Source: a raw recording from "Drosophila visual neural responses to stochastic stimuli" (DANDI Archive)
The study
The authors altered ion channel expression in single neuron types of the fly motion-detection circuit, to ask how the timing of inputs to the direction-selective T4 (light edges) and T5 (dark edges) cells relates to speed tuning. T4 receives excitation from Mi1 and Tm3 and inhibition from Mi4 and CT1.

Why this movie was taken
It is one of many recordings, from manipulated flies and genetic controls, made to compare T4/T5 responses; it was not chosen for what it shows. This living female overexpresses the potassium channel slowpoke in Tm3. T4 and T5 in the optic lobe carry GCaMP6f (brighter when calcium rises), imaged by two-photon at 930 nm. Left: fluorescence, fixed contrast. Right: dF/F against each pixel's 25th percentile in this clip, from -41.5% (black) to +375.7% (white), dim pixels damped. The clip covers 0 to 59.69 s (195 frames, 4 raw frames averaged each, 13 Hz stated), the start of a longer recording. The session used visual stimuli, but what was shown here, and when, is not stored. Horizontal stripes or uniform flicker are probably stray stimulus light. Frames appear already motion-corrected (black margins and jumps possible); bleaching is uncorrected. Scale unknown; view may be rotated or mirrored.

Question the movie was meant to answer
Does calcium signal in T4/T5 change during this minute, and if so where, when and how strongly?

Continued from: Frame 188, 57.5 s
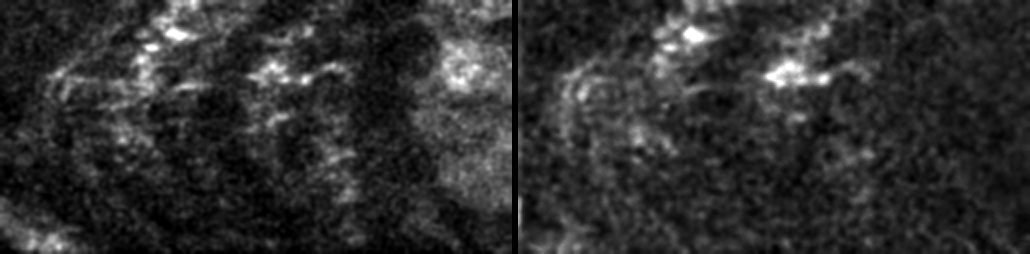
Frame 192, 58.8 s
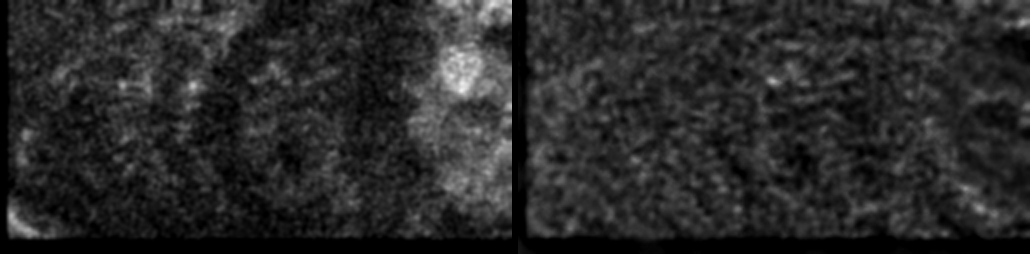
The driven T4/T5 cells now recover, arbors first and flanking neurites later, as their input ends or the stimulus leaves the columns in view. By 57.8 s the outer patches near the tissue's upper edge have begun to dim and the inner neuropil's linking line has largely faded. The last outer patches, at the field's edge, remain about 150 to 200% dF/F at 58.2 s and are near rest by 58.8 s. The line's arc-side end declines in place, leaving one small spot at 58.8 s. That tail probably reflects a larger calcium load, or slightly longer input, being cleared by extrusion and GCaMP6f unbinding. No new columns join, so the advance seen at 57.5 s has stopped within view.

The curved fibres beyond the outer cluster stay raised through 58.2 s and have halved by 58.5 s, which favours slower calcium in neurites, as at 34.2 s. The brightest part of the rounded mass is also up by nearly a fifth at 58.2 s, as it was at 8.6 s, while the rest stays flat.

The tissue shifts from 58.2 s, and neuropil outlines weaken by 58.8 s, so changed focus may exaggerate the final drop. The rounded mass's new dark and bright rims at 58.8 s fit this movement better than calcium entry.

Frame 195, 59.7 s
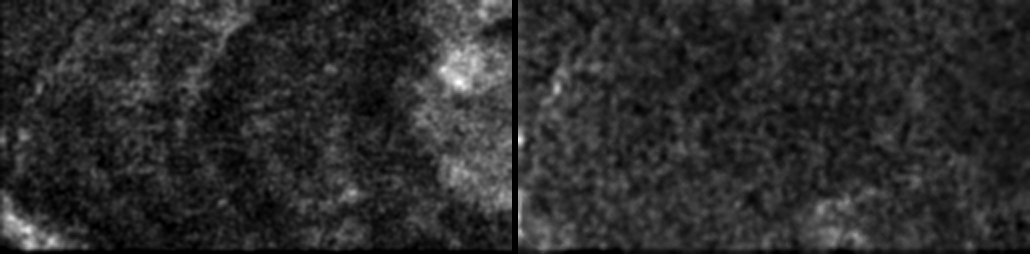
The last driven T4/T5 arbors return to rest, and a weak new response probably begins as the clip ends. The spot at the inner neuropil's arc-side end is lost in the grain by 59.1 s, so calcium there was cleared within about two seconds of its peak.

From 59.4 s a patch near the tissue's lower edge brightens, spreading at about 150% dF/F by 59.7 s, when beads also appear on a thin curved fibre outside the outer band. The tissue is sliding back after its shift, so movement contributes. However, the same patch lit up at 11.4 to 11.7 s, with the same fibre visible at 11.7 s, three to four seconds after an earlier sweep, and the diffuse glow is again rising. Probably the same columns are being driven a second time.

Across this minute, T4/T5 calcium was mostly at rest, broken by local responses of about 0.3 to three seconds, the strongest near the top of the dF/F scale. Almost all came while the glow was rising or falling. The sweep at 56.9 to 57.8 s closely repeats that at 8.0 to 8.9 s, about 49 s later, so most responses are probably driven by a repeating stimulus. One fly without a matched control cannot show what slowpoke in Tm3 changes.

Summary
T4 and T5 compute motion direction by comparing differently timed inputs across neighbouring columns. Effective motion should depolarize them, admit calcium and brighten GCaMP6f in matching retinotopic patches. Here the population was mostly at rest, with sparse, local responses. Almost all came while a diffuse glow, probably stray screen light, was changing. During the first brightening, activity swept along the outer band at 7.7–8.9 s, and a smaller sweep crossed the inner neuropil to the arc at 11.4–13.5 s. During the first darkening, several regions built from 20.9 s and faded in place by 23.1 s, and two of the same spots responded again at 25.8 s. The second brightening brought strong responses at 32.3–34.5 s and a chain in the inner neuropil to 38.2 s; the second darkening, inner-neuropil responses at 45.5 s and 48.9–50.8 s. The third brightening, from 56.6 s, nearly repeated the first sweep. Arbors usually cleared calcium within one to two seconds, without visible rebound. While the glow was steady, at 13.8–19.7, 38.8–43.5 and 51.1–56.3 s, they stayed at rest.

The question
The movie clearly shows that calcium signal changes. Rises are local, in the arc-shaped band, the neuropil beyond it and the inner neuropil; the strongest reach about 300–350% dF/F, near the top of the scale. The best frames are 8.3, 22.2, 32.9–33.5, 35.4, 37.5, 49.2 and 56.9–57.5 s, against quiet at 0.0 and 19.7 s. The glow follows a cycle of about 24.5 s, and in two driver-only control flies of this dataset responses also cluster at its ramps, so a shared visual stimulus is the likely driver. Responses during brightening should be mainly T4, those during darkening mainly T5; this is inferred, as the stimulus is not stored. Preferred directions cannot be read out, and with one fly of this genotype and no matched control, no effect of slowpoke in Tm3 can be judged.

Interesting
First, active sites shifted in opposite directions in the arc and the far-side neuropil at 32.9–33.5 s, but in a shared direction in the far-side and inner neuropils at 8.0–8.6 and 56.9–57.5 s. Layers with opposite direction preferences driven by several edges, or reversed maps, could explain this. The shifts are fairly certain, the explanation is not; in other work the map is inverted between medulla and lobula but not between either and the lobula plate [PMC6797552]. Mapping receptive fields and directions in each region with small moving edges would test it.

Second, thin fibres and the possible cell-body cluster peaked after neighbouring arbors and stayed bright longer, at 8.6–8.9, 33.5–34.8 and 57.5–58.2 s. Calcium may spread into neurites and somata and clear more slowly there. Confidence is moderate: the delay recurred with every brightening, but focus also changed in part; imaging volumes with a calcium-independent red marker would help.

Third, most of the rounded mass never responded, but its brightest part rose slowly by about 30% after the first sweep and nearly 20% after its repeat. It may be somata or packed processes that calcium barely reaches. The weakness of its response is fairly certain, its identity unknown; anatomical stacks and T4- or T5-specific drivers would distinguish these.

